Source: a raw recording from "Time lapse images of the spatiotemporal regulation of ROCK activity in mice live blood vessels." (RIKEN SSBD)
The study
Subcutaneous arterioles of living mice were filmed by two-photon microscopy before and after focal laser ablation, a model of vasospasm, using FRET biosensors for ROCK, ERK or PKA, or a calcium sensor in smooth muscle. Some mice received drugs or PBS.

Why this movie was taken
It is one of several PKA-sensor ablation recordings; no drug is listed. Top: total sensor fluorescence (grey, structure) and second-harmonic signal of collagen or striated muscle (blue, inferred). Bottom: FRET/CFP ratio over its baseline median, blue 0.8 through green 1.05 to red 1.3 (higher = more PKA activity), dimmed where weak, grey where saturated. Channel identities are inferred. One plane, 194 x 48 µm, 0.378 µm/pixel; 53 frames, 5.01 s apart, 0 to 263 s. Frames 1-10 are baseline; 11-16, 18-21 and 24-28 are black (no images). Ablation, not imaged, is inferred in the last pause; earlier pauses may also hold shots. Imaging resumes at frame 29 (142 s). The sensor is not specific to smooth muscle; the ratio is uncalibrated, can drift, and is unreliable in burned tissue and flowing blood. Focus and motion are uncorrected. Oblique streaks in the lumen are probably blood cells.

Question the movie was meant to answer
Do PKA activity and the vessel's form change after focal laser ablation, and if so where and when?

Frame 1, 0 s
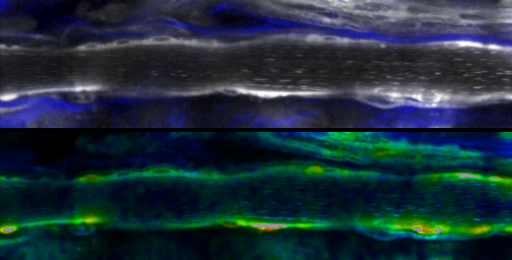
This is a living arteriole cut lengthwise by the optical plane, with a lumen roughly 18 µm across. In arterioles of this size, an endothelial lining is wrapped by about one layer of smooth muscle cells that encircle the tube and set its calibre. Calcium drives their myosin to contract, and ROCK sustains the force by restraining myosin phosphatase. PKA, activated by cAMP, generally opposes both and favours relaxation. Focal injury will test whether the wall's PKA activity shifts as the vessel responds, and whether any change stays local or spreads.

For now the vessel is open and probably perfused: its calibre is fairly even, with no focal constriction, and streaks that are probably moving blood cells fill the lumen. Small oval profiles along the wall fit smooth muscle cells or their nuclei seen in section, though the sensor also labels other cell types. Collagen-like second-harmonic signal borders the vessel, and a sensor-bearing fibrous bundle of uncertain identity runs alongside.

Most of the wall sits near or below mid-scale for PKA. The high-ratio patches coincide with the brightest, partly saturated wall segments, so they cannot be trusted as sites of high PKA activity. Their value is as a baseline for each segment.

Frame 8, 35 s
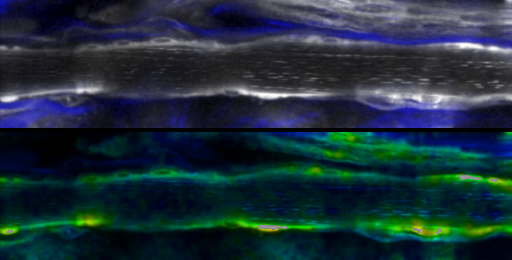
The arteriole is holding a steady resting tone. Over 35 s its walls stay in register and its calibre remains about 18 µm, with no local narrowing or wave of constriction passing along the segment. The muscle's contractile drive and its relaxing inputs therefore seem roughly balanced, though this sensor reads only the PKA arm of that balance, and slower or smaller swings in tone could escape so short a baseline.

Blood is very probably still flowing, because the lumen streaks take up a new arrangement in every frame while the wall cells beside them stay put. The 5 s interval is too long to follow individual cells or give a speed.

PKA activity in the wall shows no coordinated shift. Among the bright wall patches one reads slightly lower than at the start and another slightly higher, by 0.02-0.03, and most of these changes lie at or near saturated spots, so drift or slight focus change explains them as well as a real change in PKA activity. A later response would have to exceed this variation.

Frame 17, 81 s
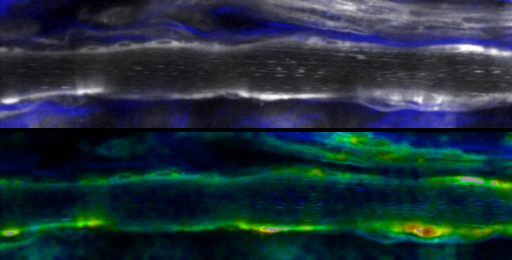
The arteriole comes through the first gap in imaging still open and still in resting tone. Its calibre stays close to 18 µm, with no pinch, break or burned spot in the wall, and the lumen streaks are again rearranged, so blood is very probably still flowing. If a laser shot was fired during this gap, it left no visible injury or spasm in this plane.

PKA activity along most of the wall remains at its baseline level. The exception is one wall segment with clustered, rounded cell profiles, where the ratio reads higher than before. A small local rise in PKA activity is possible, but this segment already read high and contains saturated spots. Its cell outlines, and an oval profile outside the wall farther along, have also blurred or changed shape, which suggests a slight shift of the tissue through focus. Without a matching rise in neighbouring segments, I would not call this a response.

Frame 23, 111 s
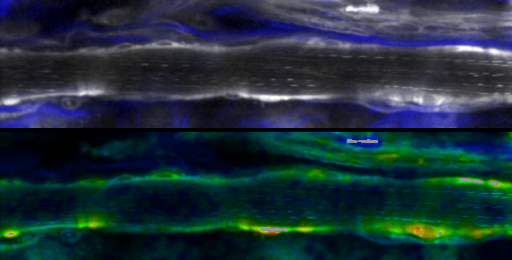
The fibrous bundle beside the arteriole has very probably been burned by a laser shot during the second gap in imaging. A sharply bounded, saturated bar about 12 µm long now lies within it, persists at 106 and 111 s, and was absent at 81 s. Heat-damaged tissue typically becomes strongly autofluorescent, so the low ratio around the bar does not show falling PKA activity. This puts the first visible injury before the last pause, and outside the vessel wall.

The arteriole has not gone into spasm. Its walls stay continuous and its calibre close to 18 µm, including opposite the burn, and rearranged streaks suggest that blood still flows.

PKA activity in the nearest wall is essentially unchanged. The high reading in the clustered-cell segment has eased, and the nearby oval profile has sharpened again, which favours a focus shift over a PKA response. One bundle patch beside the burn reads somewhat higher, but tissue displacement could explain it.

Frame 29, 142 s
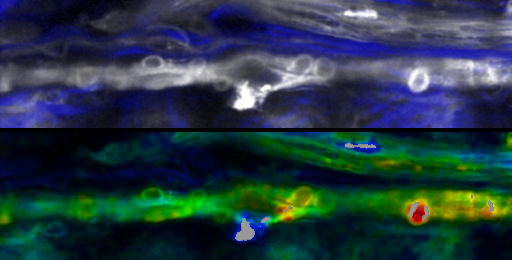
The arteriole has gone into spasm around a fresh wall burn, within the 31 s since the last image. Both walls have moved inward, taking the outer width from about 22 to 7-10 µm along the whole visible segment away from the burn. The open lumen and its blood streaks are gone, so flow has probably stopped or nearly so. The bundle's bar and nearby oval profile stay recognisable, making a focus shift an unlikely cause. Injured muscle probably floods with calcium, and signals passing between wall cells could recruit the distant ones.

Beside the saturated burn, a dark pocket persists, perhaps residual lumen where damaged muscle cannot close. Rounded cells or nuclei now bulge from the compressed wall.

PKA readings are higher unevenly: beside the burn, in one rounded profile about 65 µm away and in the wall beyond it. In these wall regions the rise is about 0.07 even at comparable brightness, while the far end of the opposite flank is unchanged. The fibrous bundle also reads about 0.06 higher, although it was displaced by about 2 µm. Real activation, possibly opposing contraction, is plausible, but saturation, the high baseline there and newly overlapping cells leave it unproven in the wall.

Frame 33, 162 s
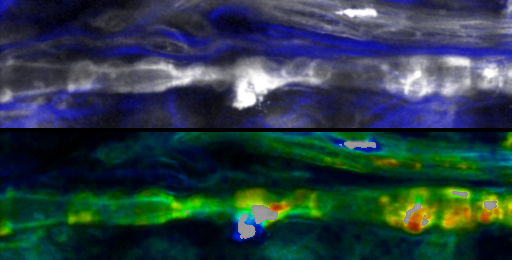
The spasm is easing from its outer parts while the injured site stays obstructed. From about 152-157 s the flanking segments widen, and by 162 s a lumen between two distinct walls tapers to within about 25 µm of the burn. The clustered-cell segment on the far side regains width too, to roughly 16 µm. Distant muscle is probably losing its contractile drive, with blood pressure reopening the tube, though renewed flow is not demonstrated.

Bright material enters the dark pocket beside the burn by 147 s and fills it by 152 s, while the pocket's outer wall moves in only about 2 µm. The pocket therefore fills more than it closes, as expected if damaged muscle cannot contract there. A platelet-rich plug is plausible, since platelets carry the sensor in PKA-sensor mice [PMC7383902], but wall collapse or burned debris could look similar. Specks just outside the wall may be debris or leaked cells.

PKA activity does not clearly track relaxation: one flank reopens with its ratio nearly unchanged. High readings now cover more of the clustered cells without climbing further, and the wall opposite the burn rises by about 0.07 as the bright material arrives. The bundle keeps its higher reading. Saturation and shifting cells keep the wall readings uncertain.

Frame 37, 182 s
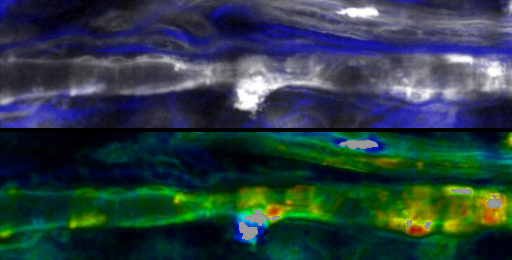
The spasm keeps retreating toward the wound, so relaxation is reaching muscle progressively closer to the burn. On the flank with the clear lumen, the walls separate steadily until they stand about 10-14 µm apart, still short of the original 18 µm, and the taper ends roughly 10-15 µm from the burn. On the other side, a darker lumen-like space appears between the burn and the clustered cells. Rounded profiles flatten against the wall, as expected of cells stretched around a reopening tube.

The neck at the burn loosens slightly but still holds dense material. Persistent contraction, collapsed wall or a plug could each keep it narrow. Small bright particles, probably blood cells, appear in the open lumen, but they do not establish through-flow.

PKA activity shows no consistent change with reopening: along the clear flank the outermost wall stays near baseline, a middle stretch gains about 0.05 and the stretch nearest the taper eases slightly. This sensor therefore gives no sign that a coordinated PKA rise drives relaxation there. On the burn's other side readings hold near their raised level overall, with local gains in rounded cells to which shifting overlap could contribute.

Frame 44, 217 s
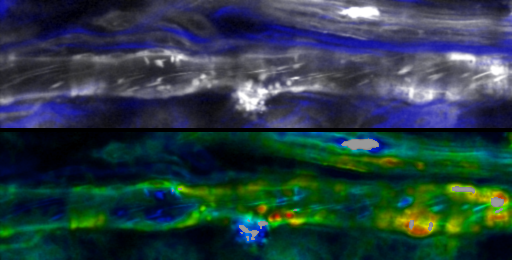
Blood flow very probably resumes between 192 and 197 s, as the spasm at the wound gives way. Bright cells first collect where the lumen tapers toward the burn. By 197 s moving streaks appear on both sides of the neck, and they rearrange in every later frame. Their slant is the same on both sides, so blood travels the same way before and after the neck. This near-simultaneous return suggests that the neck has become passable, though unseen branches could contribute. The passage beside the burn widens to roughly 8-10 µm, and the flanks to about 13-15 µm.

The new flow is uneven. At 217 s the streaks on both sides turn short and steep, after being long and shallow from 197 to 212 s. A raster scan draws slower cells this way, so blood probably slows at that moment.

Dense material within the neck thins and separates into beads 2-3 µm across. Several stay on the wall beside the burn as blood passes, so they are attached: adherent platelets are plausible, wall-cell fragments possible. Clearance of loosely packed cells and muscle relaxation may both have helped reopening.

Wall PKA readings opposite the burn decline by about 0.05 as the lumen clears, which suggests that some earlier elevation came from overlapping material; the clustered cells change little. The beads read high, while the low luminal values, arising in moving blood, say nothing reliable about PKA.

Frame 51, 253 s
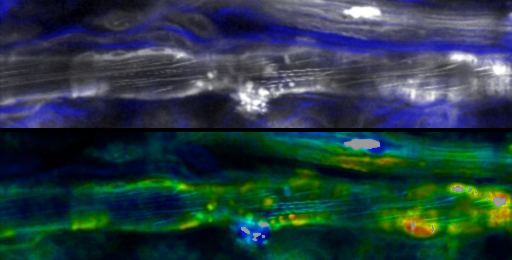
The reopened arteriole now carries sustained flow. The short, steep streaks of 217 s are gone by 223 s, replaced by long, shallow ones on both sides of the wound. Their slant matches that seen at 202-212 s and mostly keeps to it, so the slow moment was brief and flow returned to its earlier pace without a lasting gain. A passing obstruction, a pulse or changes elsewhere in the network could explain it; samples 5 s apart cannot separate these, and the frames give no absolute speed. Calibre gains only a micrometre or so, with flanks about 14-17 µm and the neck near 10 µm, so relaxation has largely levelled off.

The flow also clears loosely held cells: bright particles along the wall beyond the burn thin out and are gone by 248 s. Beads on both sides of the burn remain, so their attachment withstands the flow, as expected of adherent platelets or wall fragments.

Wall PKA readings remain nearly steady, and the clustered cells stay above their baseline. The row of beads falls by almost 0.1, which need not reflect the wall. The fibrous bundle creeps higher. Flow thus continues without a new coordinated rise of PKA in the wall.

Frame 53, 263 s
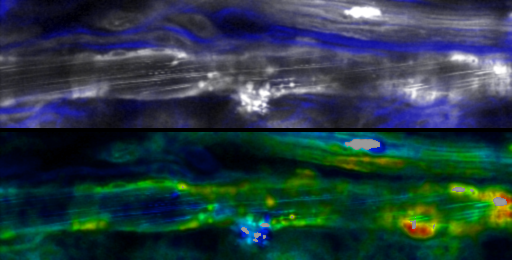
The arteriole ends the recording perfused and mostly reopened, about two minutes after imaging resumed on the spasm. Its flanks measure about 14-17 µm and the neck near 10 µm, so recovery is incomplete beside the burn. Long streaks still rearrange on both sides, fitting sustained flow.

The injured lining still appears to catch blood-borne material. A particle about 2 by 4 µm stays on the wall opposite the burn at 253 and 258 s, then is gone by 263 s, as expected of a weakly held blood cell. Hazy material with a low ratio gathers among the beads on one side of the burn; platelet recruitment is plausible, but passing cells could contribute.

PKA readings fall in several beads and rise in one clustered cell only in the last frame, too briefly to call a response. Overall, vessel form changes clearly and reversibly, whereas the sensor response is modest and one-sided. The clustered cells and the wall beyond them still read about 0.05 above baseline, the bundle about 0.1 above, and the outer end of the other flank at or below baseline. Drift across the field would not give this pattern, but movement and changed overlap could contribute, and no coordinated rise explains the relaxation. The unimaged onset could hide a brief one.

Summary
Smooth muscle encircling an arteriole sets its calibre. Calcium starts contraction and ROCK sustains it, while PKA generally favours relaxation. From 0 to 111 s this vessel held a steady tone, with a lumen near 18 µm and probable flow, even after a burn appeared in the neighbouring fibrous bundle (106-111 s). By 142 s a second burn marked its wall, and the visible segment had closed, from about 22 to 7-10 µm outer width, except for a dark pocket at the burn that then filled with bright material. Injured muscle probably flooded with calcium and recruited its neighbours, though calcium was not imaged.

From about 152 s the spasm eased, flanks first and wound last. Blood very probably flowed again by 197 s, helped by muscle relaxation and perhaps clearance of packed cells, and continued to the end with one brief slowing at 217 s. Attached beads, possibly platelets or wall fragments, remained by the burn. At 263 s the flanks measured about 14-17 µm and the neck about 10 µm.

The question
This movie answers partly. Form changes clearly: the arteriole is open at 0-111 s, closed at 142 s, reopening from the flanks at 162 s, and perfused but still narrowed at the burn from 197 to 263 s. The start of the spasm fell in the unimaged 111-142 s.

PKA readings change modestly and unevenly. By 142 s they are about 0.07 higher beside the burn and in the clustered cells about 65 µm away and the wall beyond; near the burn they later ease, but the clustered side stays about 0.05 above baseline to the end. The fibrous bundle rises too, by about 0.06 at 142 s and near 0.1 at 263 s in one patch, whereas the outer end of the other flank does not rise. Saturation, high baseline, tissue movement and overlapping cells could explain part of this. The reopening flank shows no coordinated rise, so PKA is not shown to drive recovery, though a brief early response could be missed. In two of three other ablation recordings of this sensor, part of the wall rose by about 0.2 over the first minute or two after imaging resumed, so a real PKA response is plausible here, but weaker.

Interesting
1. The bundle burn left the arteriole open, whereas the wall burn was followed by spasm. Direct damage to wall cells may be required. Confidence is moderate, because shot energies and timing are unknown. Matched shots at graded distances from the wall, with calcium imaging, would test this.

2. Relaxation advanced from the flanks toward the wound. Contractile drive may last longest in injured muscle, although a plug or wall collapse could also hold the neck shut. The order is clear; its cause is a guess. Calcium and ROCK sensors restricted to smooth muscle, with labelled platelets, could separate these.

3. Flow may still be below baseline at 263 s. Blood cells draw separate, nearly level dashes at baseline, but slanted streaks, partly broken into dashes, from 197 to 263 s, steepest at 217 s. In a raster scan, faster cells shift farther between lines, so this fits flow that returned promptly but only partly, with a momentary slowing. Confidence is low to moderate; line scans of labelled red cells would measure speed.

